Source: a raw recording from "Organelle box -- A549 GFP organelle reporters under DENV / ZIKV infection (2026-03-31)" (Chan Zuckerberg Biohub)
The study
Live human A549 lung adenocarcinoma cells, each well carrying one GFP-tagged organelle marker, were imaged in 3D every 6 h on a spinning-disk confocal in two uninfected wells, one Dengue-virus well and one Zika-virus well. The collection allows organelles and cell shape to be compared across these conditions.

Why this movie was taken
It is one of 17 uninfected control fields for this marker (wells A6 and B6), here from well B6; no virus was added. Left: GFP-RAB11A, a marker for recycling endosomes, as the archive's maximum projection, which may not span the whole cell depth. Right: label-free phase of the same field, one plane, reconstructed from brightfield. Four frames, at 0, 6, 12 and 18 h after the first; filming began a few hours after virus was added to the infected wells. Scale 0.352 µm per pixel. GFP is shown with gamma 0.7 and fixed contrast, and the brightest parts can saturate. Bleaching, drift and focus are not corrected. Cells can move, divide or detach unseen between frames. Fields of one well may overlap and are not independent replicates. The field was not chosen for what it shows.

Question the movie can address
Without virus, what do the RAB11A signal and the cells' number, shape and arrangement do over 18 h?

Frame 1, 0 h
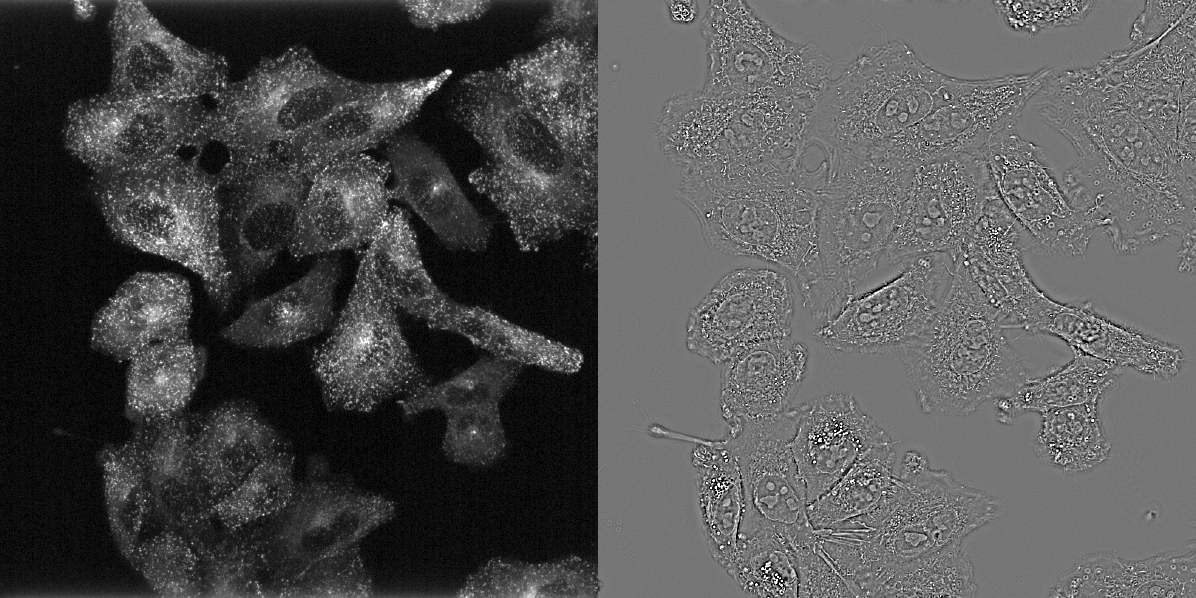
These A549 cells, which derive from lung epithelium, use RAB11A to return internalised membrane and receptors to the surface. In its GTP-bound form this small GTPase sits on recycling endosomes and recruits effectors that link them to motors. In many cell types the endosomes gather around the centrosome, and carriers leave from there along microtubules and actin. Flaviviruses rework host membranes, so this virus-free field shows how much the compartment and the cells vary on their own over 18 h.

At the start, the cells are spread and adherent, in loose islands with open substrate around them and room to migrate or divide. Phase shows intact nuclei with clear nucleoli, and no obvious mitotic figure. GFP-RAB11A marks many small puncta out to the cell margins, and several cells also have a brighter cluster beside the nucleus, probably the pericentriolar recycling compartment. One tapered cell concentrates signal at its tip, which may reflect carriers delivered there, though a thicker tip would also look brighter in projection. Puncta over nuclei probably lie above or below them. Some cells are dim and diffuse with one compact focus, others densely punctate, so the marker's level and distribution already differ between neighbours without virus.

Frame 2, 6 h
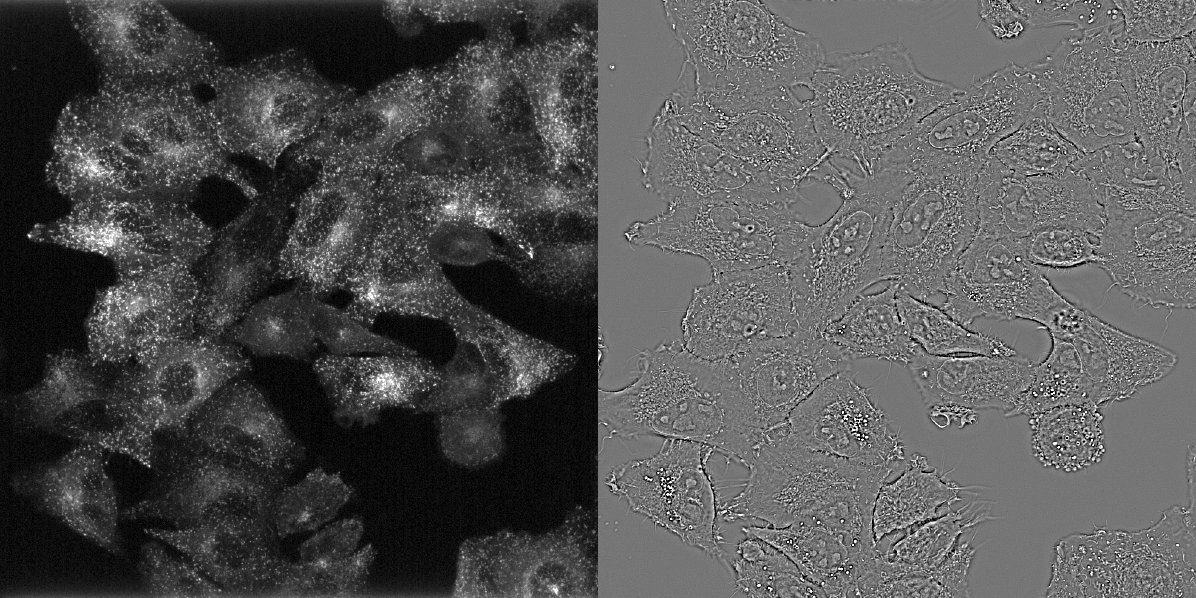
Over these 6 h the uninfected cells migrate, spread and probably proliferate, while their recycling compartment keeps its basic layout. The central and right-hand islands have largely merged as cells filled the cleft between them, though open substrate remains lower down. The two compact neighbours on the left seem to have flattened into broader cells, which would fit daughters spreading after an earlier division.

Where one dim cell with a single RAB11A focus lay, two dim neighbours now each carry a focus. They are probably its daughters, each with its own pericentriolar compartment, but the division was not seen and a similar cell could have moved in. Other cells still combine scattered puncta with a juxtanuclear cluster, brighter in some, through either gathering of endosomes or local thickness.

One cell at the lower right has rounded and looks granular, with dim, diffuse RAB11A; it could be stressed or entering mitosis. Neighbours still differ widely in marker level.

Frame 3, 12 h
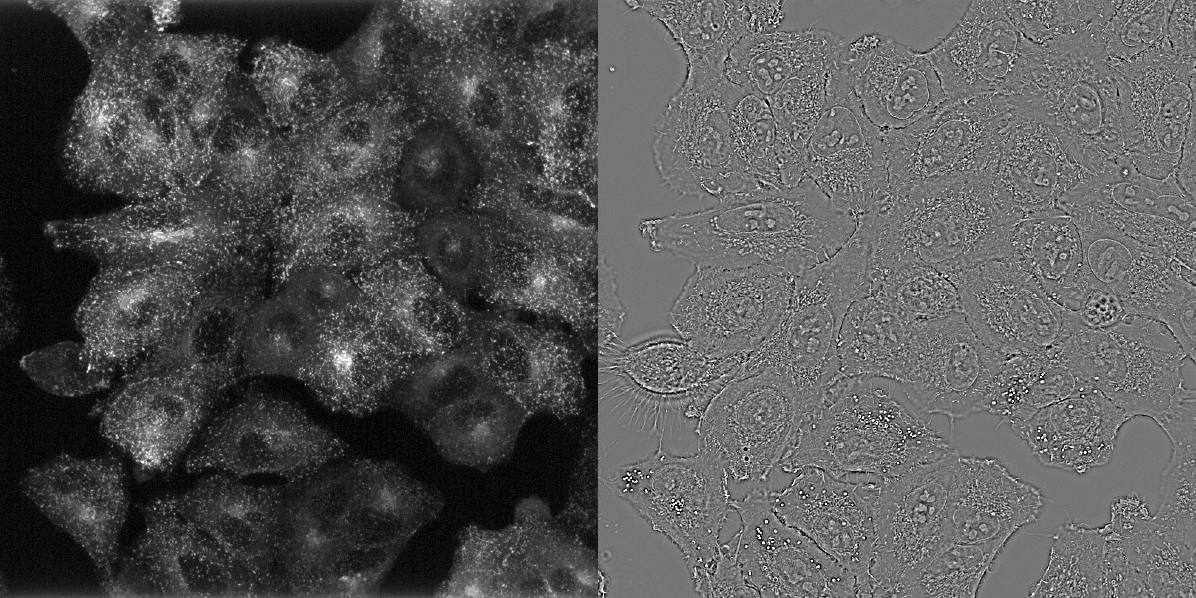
The uninfected cells keep closing into a sheet: neighbours spread and migrate across the central and right-hand gaps, leaving open substrate mainly along the margins and lower down. Division probably contributes, because about six nuclei crowd the upper-left cluster where about three lay at 6 h. The rounded, granular cell at the lower right has probably flattened, since a spread, granular cell with a visible nucleus now lies there. That argues against the cell having been dying. Its dim, granular partner is still beside it with no third such cell, so temporary rounding is likelier than a completed division. Two compact neighbours in the lower island also appear to have broadened, as post-mitotic daughters would.

At the left edge, a spread cell has probably contracted to a narrow body trailing retraction fibres, which still anchor it to the substrate. Its RAB11A is dim, without a clear central focus. It may be entering mitosis or detaching.

RAB11A elsewhere still marks scattered puncta and juxtanuclear clusters. The dim cells keep their foci, consistent with stable expression differences. A few short linear elements, perhaps tubular or moving carriers, lie among the puncta, but puncta overall are no more elongated than before, so the compartment has not visibly tubulated.

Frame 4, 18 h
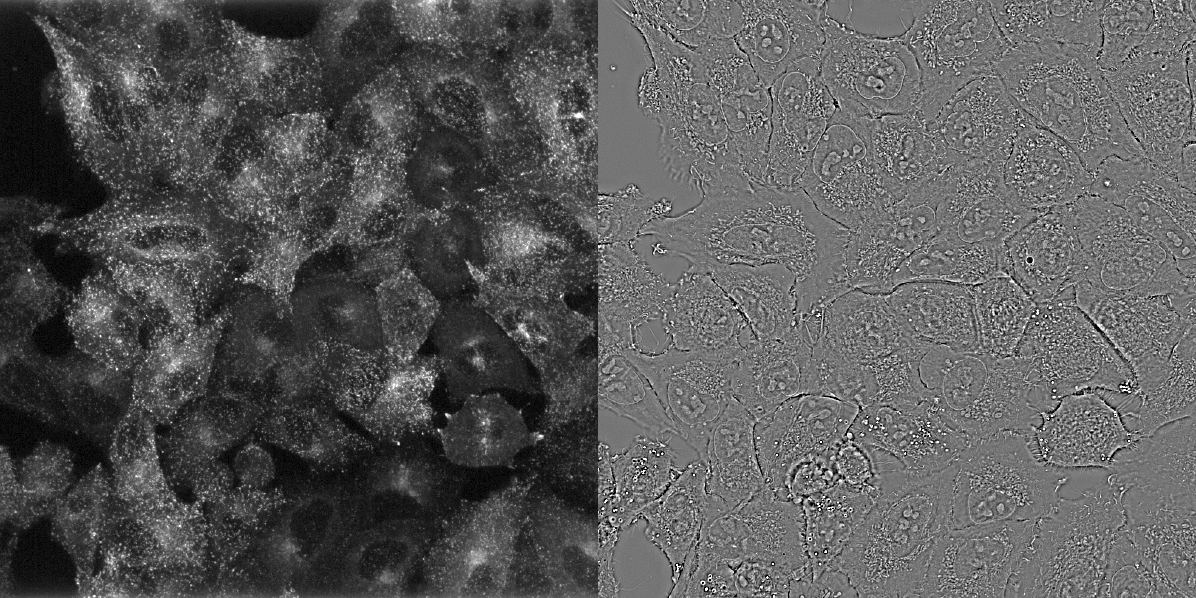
The uninfected cells have nearly completed a sheet, probably by spreading, migrating and dividing: they now cover about 95% of the field, the lower cleft is largely bridged, and many are more tightly packed. Where the fibre-anchored cell was, two dim, flat neighbours with similar nuclei meet along a straight border. They are probably its daughters, so its contraction was likelier mitotic rounding than death, although cells could have moved in.

Not every cell is settled. At the lower right, a granular cell is contracted to pointed corners with retraction fibres. Its RAB11A forms two foci about 6 µm apart within a line of puncta, and neither phase nor RAB11A shows a clear nucleus. It may be entering mitosis with recycling endosomes at two separating centrosomes, since RAB11 endosomes associate with centrosomes in dividing HeLa cells [PMC8933627]. A stressed, contracted cell remains possible, because no channel marks chromosomes or centrosomes. Two small, rounded, blebbed bodies lie side by side among the lower cells, and at least one carries RAB11A puncta. They may be dying cells, as occurs at low levels in healthy cultures, or blebbing daughters of a recent division.

The dim central neighbours broadened yet kept their juxtanuclear foci and low marker level. Crowding therefore altered cell shape more than RAB11A layout.

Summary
In A549 cells, RAB11A helps return internalised membrane and receptors to the surface, cycling between GDP-bound and GTP-bound states and linking recycling endosomes to motors. In this uninfected field, the cells turned loose islands into a near-complete sheet, from about 60–65% of the field at 0 h to about 95% at 18 h. By 6 h they had spread across much of the gap between the central and right-hand islands, and by 12 h most open substrate lay along the margins and lower down. At 18 h the lower cleft was largely bridged and cells were more crowded, probably through migration, spreading and division together, though no division was followed through. One lower-right cell had rounded at 6 h and had probably respread by 12 h, when another cell at the left edge had contracted on retraction fibres; two dim neighbours, probably its daughters, lay there at 18 h. At 18 h a contracted cell with two RAB11A foci may have been entering mitosis, and two blebbed bodies were either dying cells or recent daughters. Throughout, RAB11A marked scattered puncta plus juxtanuclear clusters in many cells, so the recycling compartment kept its basic layout while the cells changed shape and neighbours.

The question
Partly answered. Recognisable nuclei, counted by eye, rose from nearly 30 at 0 h to about 50 at 18 h, but 6 h gaps cannot fully separate division from cells entering. Cells changed from island members with free edges to closely apposed neighbours, often more compact, with some rounding or contraction (6, 12 and 18 h). Two other uninfected fields also filled in over 18 h, so the closure is not peculiar to this field. RAB11A stayed punctate with juxtanuclear clusters, puncta became no more elongated over time, and cells differed widely in level at every time. Absolute level cannot be judged, because bleaching, focus and cell thickness also affect brightness. This field gives a baseline for variation, not an infection comparison.

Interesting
1. Dim cells with diffuse RAB11A and one focus often occur in pairs: the lower-right pair is already there at 0 h, and a central pair appears at 6 h where one dim cell lay. Sister cells may inherit a low expression level, or more RAB11A may be cytosolic and GDP-bound. I am moderately sure of the grouping but not the cause. Frequent imaging with lineage tracking, plus centrosome and total-RAB11A staining, would test this.

2. RAB11A is bright at some pointed tips: the tapered cell at 0 h, a protrusion at 6 h and corners of the contracted cell at 18 h. Carriers may return adhesion receptors there; in A549 cells the recycling effector RCP supports motility and N-cadherin levels [PMC5739595]. Confidence is low, since thick or retracting tips also look bright. A volume marker and adhesion-receptor recycling assays would help.

3. Some cells in the lower islands hold many refractile granules, most clearly at 0 to 12 h. These could be lipid droplets, vacuoles or lamellar bodies, though A549 cells form multilamellar bodies mainly after long-term culture [PMC5085087]. The granules are clear; their identity is not. Neutral-lipid dye and LAMP1, ABCA3 or LAMP3 staining would distinguish them.

